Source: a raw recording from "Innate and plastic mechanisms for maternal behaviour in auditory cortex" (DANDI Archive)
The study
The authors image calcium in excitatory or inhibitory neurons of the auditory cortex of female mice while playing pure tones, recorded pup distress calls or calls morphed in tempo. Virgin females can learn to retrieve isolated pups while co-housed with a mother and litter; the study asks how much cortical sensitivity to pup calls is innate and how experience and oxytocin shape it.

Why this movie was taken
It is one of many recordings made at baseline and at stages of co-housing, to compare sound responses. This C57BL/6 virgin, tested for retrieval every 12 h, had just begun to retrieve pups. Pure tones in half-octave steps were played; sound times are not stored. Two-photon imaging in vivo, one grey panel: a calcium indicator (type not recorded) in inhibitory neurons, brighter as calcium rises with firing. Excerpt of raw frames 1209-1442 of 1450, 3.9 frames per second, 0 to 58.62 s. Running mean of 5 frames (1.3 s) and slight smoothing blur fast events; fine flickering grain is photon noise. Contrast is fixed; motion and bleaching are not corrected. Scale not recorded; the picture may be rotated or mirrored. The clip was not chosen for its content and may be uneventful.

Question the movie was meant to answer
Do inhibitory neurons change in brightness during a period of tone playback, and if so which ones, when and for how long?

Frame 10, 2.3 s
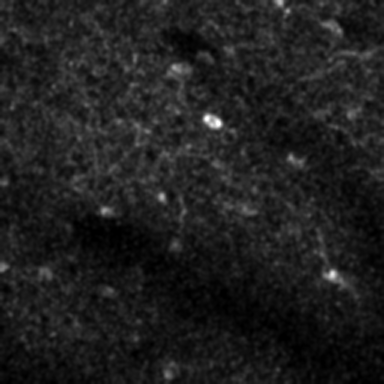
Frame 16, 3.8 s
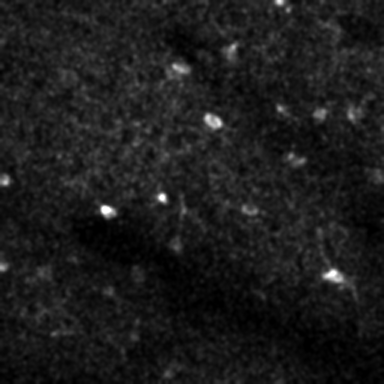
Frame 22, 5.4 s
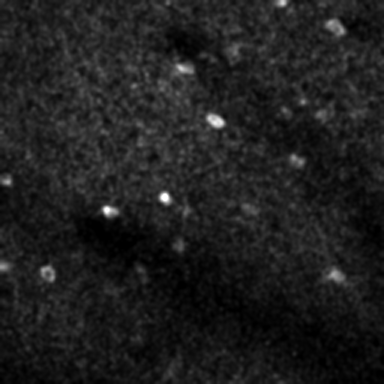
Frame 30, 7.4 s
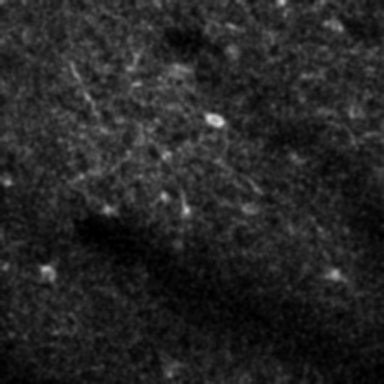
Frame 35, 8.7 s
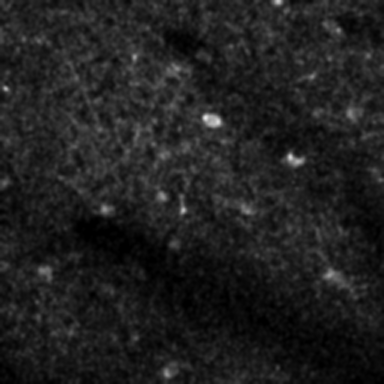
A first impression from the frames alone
Different structures seem to repeat after the same interval of about six beats (30 to 31 s), as if the tone order repeats. Seen: the row somata brighten after the pulses at 2.8 and 33.5 s, the triangular soma peaks near 7.7 and 38.7 s, and the faint band soma with the neurite leading to it stands out near 23 and again near 54 s. Each pair is 30 to 31 s apart, about six of the 5.1 s beats. The kinked process of 23 s may return faintly at 53.5 s. Inference: six stimuli could be repeating in a fixed or similar order, so these repeats would be the same tone heard twice. That would give tone identity without the sound log and support stimulus tuning over movement. Against it: the band soma also answers at 49 s with no clear partner near 18 s, the long straight neurite of 8 s is not obvious at 38.4 s, the oval cell's slow bouts do not follow the cycle, and under two cycles fit in the clip.

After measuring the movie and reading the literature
Tone order seems to repeat every nine, not six
Brain tissue in this movie flashes every 5.1 seconds and one cell lights up twice, six flashes apart, but four other tone recordings point to a sound order that repeats every nine flashes, so the six-flash match is probably chance or a cell that answers more than one tone.

Inhibitory neurons and the felt of processes around them brighten together every 5.12 s, 20 raw frames, with nearly the same phase from file start in five tone recordings from four mice. A tone player started with the microscope would give this; movement would not.

The six-beat repeat is real in one structure. A triangular soma flashes at about 7.9 and 38.7 s and at no other beat (z 6.4 and 6.9, others at or below 2.0). It is the only one of 8 narrowly answering sites in the clip with a six-beat partner. The band soma rises at 23 and 54 s but most at 49 s; row somata and the kinked process do not repeat cleanly. Whole maps six beats apart are no more alike than others (0.030 against 0.043). Pulse size agrees at six (p 0.045, uncorrected) but more at three (p 0.003).

Other recordings argue for nine. By median split, pulses agree in 10 of 12 pairs nine beats apart and in 15 of 26 six apart. Beats numbered from file start match across recordings modulo nine (p 0.007 after choosing among nine periods), each movie is predicted by the others (r 0.47-0.86), and the true alignment ranks 13th of 6,561. In three other movies 25 of 60 narrow-site tests find a nine-beat partner and 9 of 96 a six-beat one. Recording lengths hold 72 and 45 slots, both multiples of nine. That the steps are nine half-octave tones is inferred.

Against nine: the main clip does not show it (p 0.66 with two pairs; 0 of 5 site tests), the triangular soma misses beat 71, the lag-nine map excess vanishes when pulse size is controlled, and nine was first seen by eye in these data. Period six also agrees across all five movies uncorrected (p 0.002), losing it when main and other5 are left out (p 0.30). Random order is not excluded.

Processing: a running mean of 3-7 frames widens pulses but cannot create matches 120 or 180 frames apart; registration removed most drift. Excerpting to one minute does matter: it leaves only 12 nine-beat pairs and makes chance six-beat matches easy to pick, and baselines at the clip ends are one-sided.

The source paper could not be read and the record gives no order. Nearest opened work shows that repeated tones recruit differing cells (PMC12685297), so single somata are weak markers of tone identity. This is ordinary tone-locked activity; what is left as new is a partial, unverified rebuilding of a missing stimulus log.

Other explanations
1. Six tones in fixed order (the reader's). For: triangular soma; main pulse size at six (p 0.045 uncorrected); other5 also p 0.045; pooled across-movie agreement at period 6 p 0.002 uncorrected with all five movies; templates positive in 4 of 5. Against: across-movie p rises to 0.073 without other5 and 0.30 without main and other5; other6, same mouse and stage, has beats 48, 49 strong but 54, 55 weak and 50, 51 weak but 56, 57 strong; no map excess. About 8%.

2. Random or block-random order. For: common practice in the field; the main clip shows no clear nine. Against: k mod 9 agreement across mice and the file-start alignment. Under this order beats 62 and 68 could be the same tone. About 20%.

3. Another fixed order (e.g. three or longer cycle). For: main pulse size agrees at lag 3 (p 0.003). Against: lag 3 is not favoured in the other movies (p 0.63, 0.40, 0.15, 0.98). About 4%.

4. Movement or arousal. For: 2.9 px shift overlaps the first triangular event. Against: the second has none and pulses stay on the frame clock. Possible for single somata, unlikely for the pulses.

5. Laser or acquisition artefact. Against: pulse size varies, sites are selective, neurites light individually. Under 3%.

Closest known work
Nearest, PMC12685297 (opened): two-photon imaging of mouse auditory cortex; repeats of the same tone activate differing ensembles. Same: unreliable somatic answers to a repeated tone. Differs: 2-3 tones in known random order, mostly excitatory cells, no order recovered.

PMC5519560 (opened): neuropil in mouse V1 responds more reliably than neighbouring somata. Same: neuropil as the steadier signal. Differs: visual gratings, known stimuli.

PMC7269667 (opened): double-peaked frequency tuning in mouse and ferret auditory cortex. Relevant because a soma could answer two tones. Differs: pseudorandom order, known.

PMC8387235 (opened): related study; tones in pseudo-random sequence at 0.5-1 Hz to locate cortex, not this protocol.

PMC5191967 and PMC4409554: not available.

Left as new: no biology; only the inferred slot timing and nine-step order for these archived files.

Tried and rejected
Lag-6 map excess in main: none. Lag-9 map excess: removed by pulse-size correction, so not counted. Period 8, suggested by raw autocorrelation near 41 s: not supported beat by beat. Partner counts of narrow sites: favour nine in three other movies, 0 of 5 in main; sites share neuropil and strong pulses (in other2 nearly all from the single pair 58, 67), so they are supporting only. Coarse 7 of 7 agreement depends on the cut: with a median split over five movies it is 10 of 12, and 15 of 26 at six. Pup-call movie also shows a low lag-6 difference (0.89 against 3.19 at lag 9), so a low lag-6 value can arise without this tone sequence. First script failed at plotting.

